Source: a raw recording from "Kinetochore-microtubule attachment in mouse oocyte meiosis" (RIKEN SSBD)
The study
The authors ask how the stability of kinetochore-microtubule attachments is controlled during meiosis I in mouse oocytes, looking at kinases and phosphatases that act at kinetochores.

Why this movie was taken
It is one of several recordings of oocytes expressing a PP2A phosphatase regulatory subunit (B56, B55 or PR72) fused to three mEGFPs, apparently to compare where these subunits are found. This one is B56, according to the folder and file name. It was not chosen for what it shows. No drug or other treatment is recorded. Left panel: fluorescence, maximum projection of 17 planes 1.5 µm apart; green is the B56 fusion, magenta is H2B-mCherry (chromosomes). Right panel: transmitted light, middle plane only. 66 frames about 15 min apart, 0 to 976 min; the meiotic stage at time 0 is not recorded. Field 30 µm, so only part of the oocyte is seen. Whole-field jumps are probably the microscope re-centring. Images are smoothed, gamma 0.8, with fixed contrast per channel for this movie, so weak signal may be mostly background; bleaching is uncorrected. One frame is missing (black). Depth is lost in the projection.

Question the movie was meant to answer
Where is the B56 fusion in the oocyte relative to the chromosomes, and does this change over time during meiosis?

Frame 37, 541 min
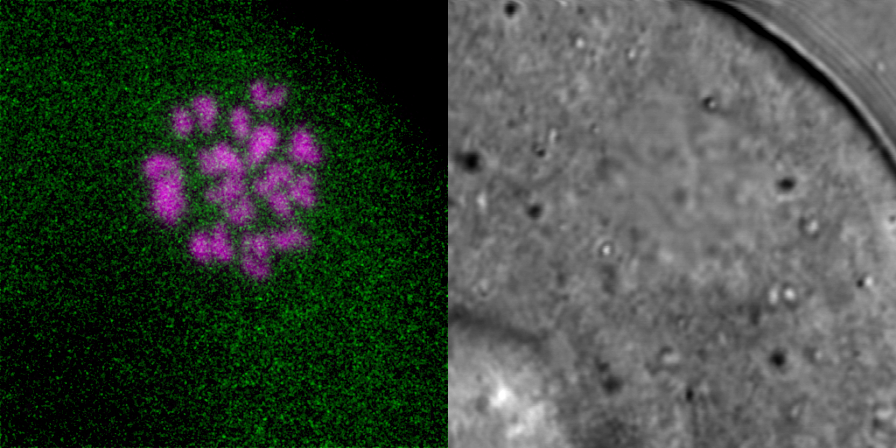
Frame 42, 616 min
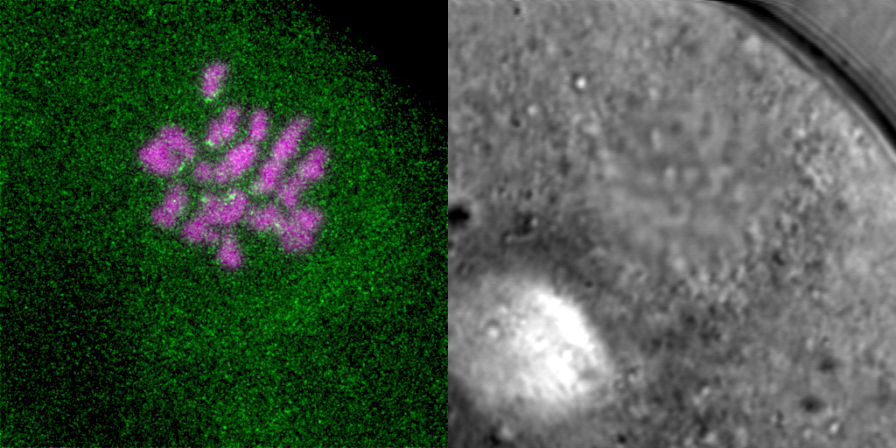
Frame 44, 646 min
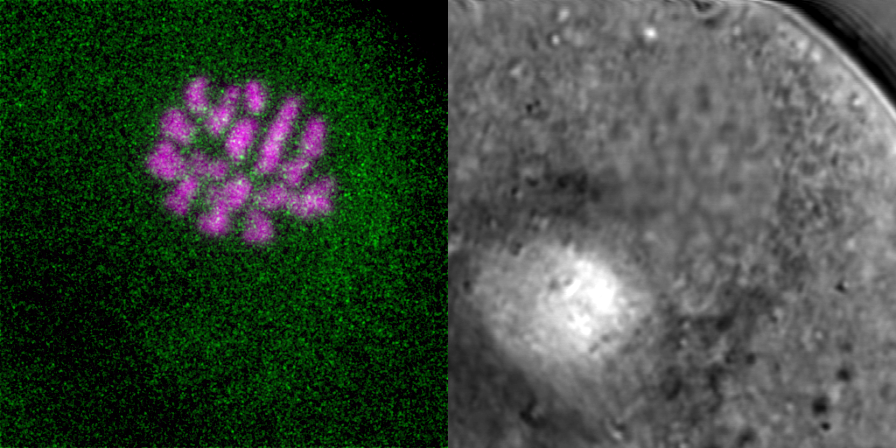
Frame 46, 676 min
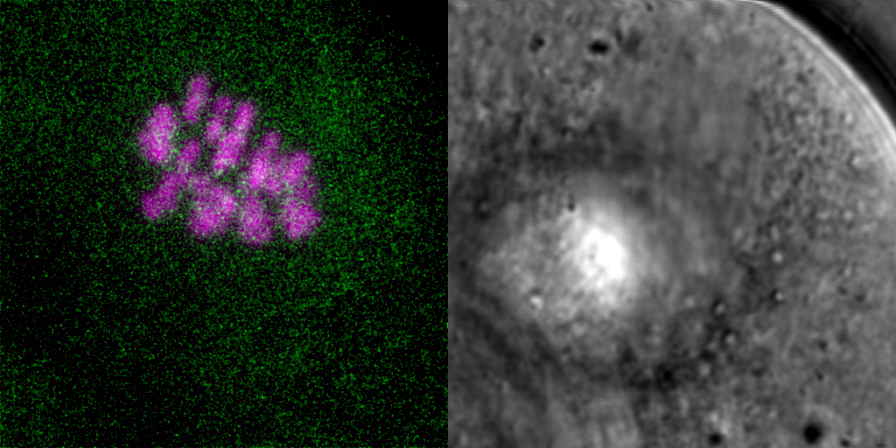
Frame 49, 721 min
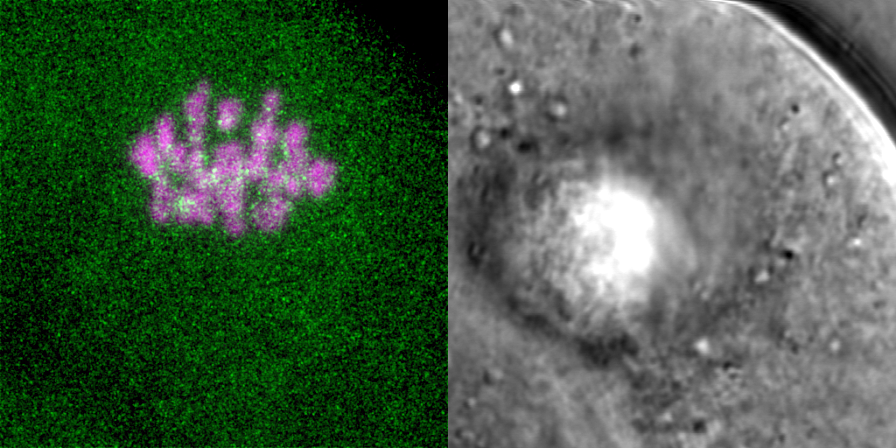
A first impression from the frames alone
B56 keeps accumulating at the plate middle for about seven hours of meiosis II. Seen: B56 is barely above the cytoplasm over the dyads at 541 min. Puncta appear around 601-616 min, form a line through the plate middle by about 826 min, and stay strong to the end while the nearby diffuse signal is flat or dim. Outer arm tips stay nearly bare. The rise continues long after the plate has formed, so it does not look like a simple attachment-stage signal that saturates at alignment. Established: Sgo2 and BubR1 both recruit PP2A-B56. In other work Sgo2 returns in metaphase II, although pericentromeric cohesin is poorly protected there. Inference: slow loading may track Sgo2 return, centromere maturation or continuing synthesis of the fusion. The background describes a question about meiosis I, so the size and duration of the meiosis II rise stand out.

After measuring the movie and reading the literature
Phosphatase B56 builds up through egg meiosis II
In four of four mouse eggs a tagged phosphatase subunit (B56) builds up on the chromosomes during the second meiotic division, strongly in three, and in the two eggs where it was measured the signal also grows along the chromosome arms and not only at the plate middle.

After the first meiotic division, mouse eggs rebuild a spindle and wait at metaphase II. The first reader saw B56, a targeting subunit of the phosphatase PP2A, build up along the middle of the meiosis II plate for about seven hours.

What could not be tested comes first: no 3D data, no receptor label or depletion, no endogenous B56, and the source paper could not be read.

The rise is there in 4 of 4 B56 eggs, weak in L12, where chromosomes are scattered. Summed over the plate and corrected for cytoplasm, B56 grew 3.6-fold in the main movie; H2B grew 1.4-fold, leaving about 2.6-fold (1.75 to 3.5 across eggs). Only the main movie and L23 keep rising without flattening. One B55 and one PR72 egg show no rise, although those movies end earlier in meiosis II and have a single egg each.

The placement needs correcting. In the main movie the middle did gain on the tips first, then the tips caught up; they more than double. In L23 the dyads lie apart and face-on. B56 first marks one end of each dyad, as expected of mouse centromeres, which sit at a chromosome end; later the whole dyad is green. Centromere contrast ends at about its meiosis I maximum, whereas arm signal reaches 0.25 by frame 54, ten times its meiosis I value. I measured arms in two eggs only. In the main movie arms grow about as fast as spots, so the picture of two pools rests chiefly on L23.

Could the projection make this? A projection cannot place a spot's depth, and haze between L23 dyads also grows, to about a fifth of the arm signal. But dyad-shaped outlines before frame 58, and the absence of green over equally compact B55 and PR72 plates, argue against projection as the main cause. Bleed-through is unlikely: at frame 28 in L23 brighter H2B shows almost no green. The polar body is dim in absolute terms, but so is its cytoplasm, so I do not claim that its chromosomes lack B56.

The cause is untested. The record's abstract describes progressive B56 recruitment to meiosis I kinetochores through BubR1, so the centromeric part is probably known behaviour repeated. Sgo2, another receptor, returns at metaphase II, described as a crescent at the centromeric end; Sgol2 with PP2A lies on arms in early meiosis I, where it declines. One study finds PP2A falling in ageing eggs, opposite to this rise. An exogenous fusion filling weak sites, or sixteen hours of imaging, could explain the arms. Staining endogenous B56 on spreads early and late in arrest would decide.

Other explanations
1) Overexpressed fusion slowly filling weak chromatin sites (0.35). For: exogenous 3xEGFP fusion; L7 cytoplasm is higher in meiosis II than in I; L12 ring rises. Against: L1 arm signal is almost nil in MI at similar ring levels (0.07-0.19). Untested; display scales differ per movie, so expression cannot be compared between eggs.
2) Geometry: compaction, overlap, plate turning or nearing the objective (main cause 0.07; contributes 0.5). For: H2B integral rises 1.4-1.55x in every B56 egg; L1 minor axis 10.7 to 7.4 um. Against: the H2B-normalised rise remains 1.75-3.5x; L23 rises with dyads apart (frames 34-56); PR72 H2B rises 1.5x with B excess negative throughout, B55 compacts with excess falling.
3) mCherry bleed-through or green photoproduct (0.03). Against: L23 frame 28, H2B 0.70 with green excess 0.009; polar-body chromosomes (frames 44-54) stay at 0.01-0.06 against 0.11-0.28 in the egg. Limit: this is 1 polar body, partly out of field. Relative to its own dim cytoplasm (0.006-0.011, at the floor) its enrichment can equal the egg's, so it is not evidence that polar-body chromosomes lack B56.
4) Kinetochore BubR1-PP2A-B56 alone, as in meiosis I (0.15). For: centromeric spots, MI precedent, and the modest L1 arm/spot change. Against: L23 dyad-shaped signal.
5) Light damage or ageing over about 16 h (0.15). For: every egg was imaged throughout; L12 is abnormal. Against: the rise starts at meiosis II entry; B55/PR72 eggs at 14-15 h do not show it. Not excluded.

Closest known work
Nearest opened: PMC7072534 (passages read), a review summarising the source: B56 accumulates progressively at MI kinetochores by a timer. Same: slow B56 rise. Differs: MI, kinetochores. Left as new: the same rise followed live in meiosis II (4 of 4 eggs) and its spread onto arms (2 eggs).
PMC12436617 (passages read): Sgo2 leaves pericentromeres at MI exit and returns 'at high levels' into metaphase II. Same: return of a B56 receptor. Differs: no hours-long B56 record on MII arms in the passages read.
PMC5457479 (passages read): Sgol2 with PP2A lies on bivalent arms early in MI and declines; persists with excess Cdk1. Same: an arm pool. Differs: MI, opposite direction.
PMC3816256 (passages read): Sgol2 recruits PP2A-C in MI. Differs: fixed MI.
PMC8013787 (passages read): Sgol2 between kinetochores at metaphase II, a crescent at the centromeric end. Differs: no arm signal described; not B56.
PMC5612927 (passages read): Sgo2-PP2A still recruited to MII centromeres. Differs: centromere only.
PMC8967304 (passages read): in 6-12 h aged MII eggs PP2A falls while SGO2 more than doubles; the PP2A result is opposite in direction to this rise.
PMC8629431 (passages read): SGOL2 near centromeres; no B56 time course.
PMC12871464 (abstract opening only; not opened): SGO2 on arms of hybrid MI oocytes with high BUB1.

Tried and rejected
First all-frame measurement picked wrong clusters around anaphase I and took in a bright green body in the polar body (L12, L7); meiosis II was re-measured from hand-chosen start frames. The chromosome/ring ratio was dropped because the L23 ring is near the display floor. L1 spot contrast was rejected because B55 and PR72 give equal values from noise. The claim that polar-body chromosomes lack B56 was withdrawn: they carry weak spots, and their excess relative to local cytoplasm is not lower. A comparison of cytoplasm brightness between movies was withdrawn because display scales differ. L7 polar-body chromosomes, frames 35-37, were not used because the green body overlaps them. Not run: arm measurement in L7 and L12, the second B55 and PR72 movies.

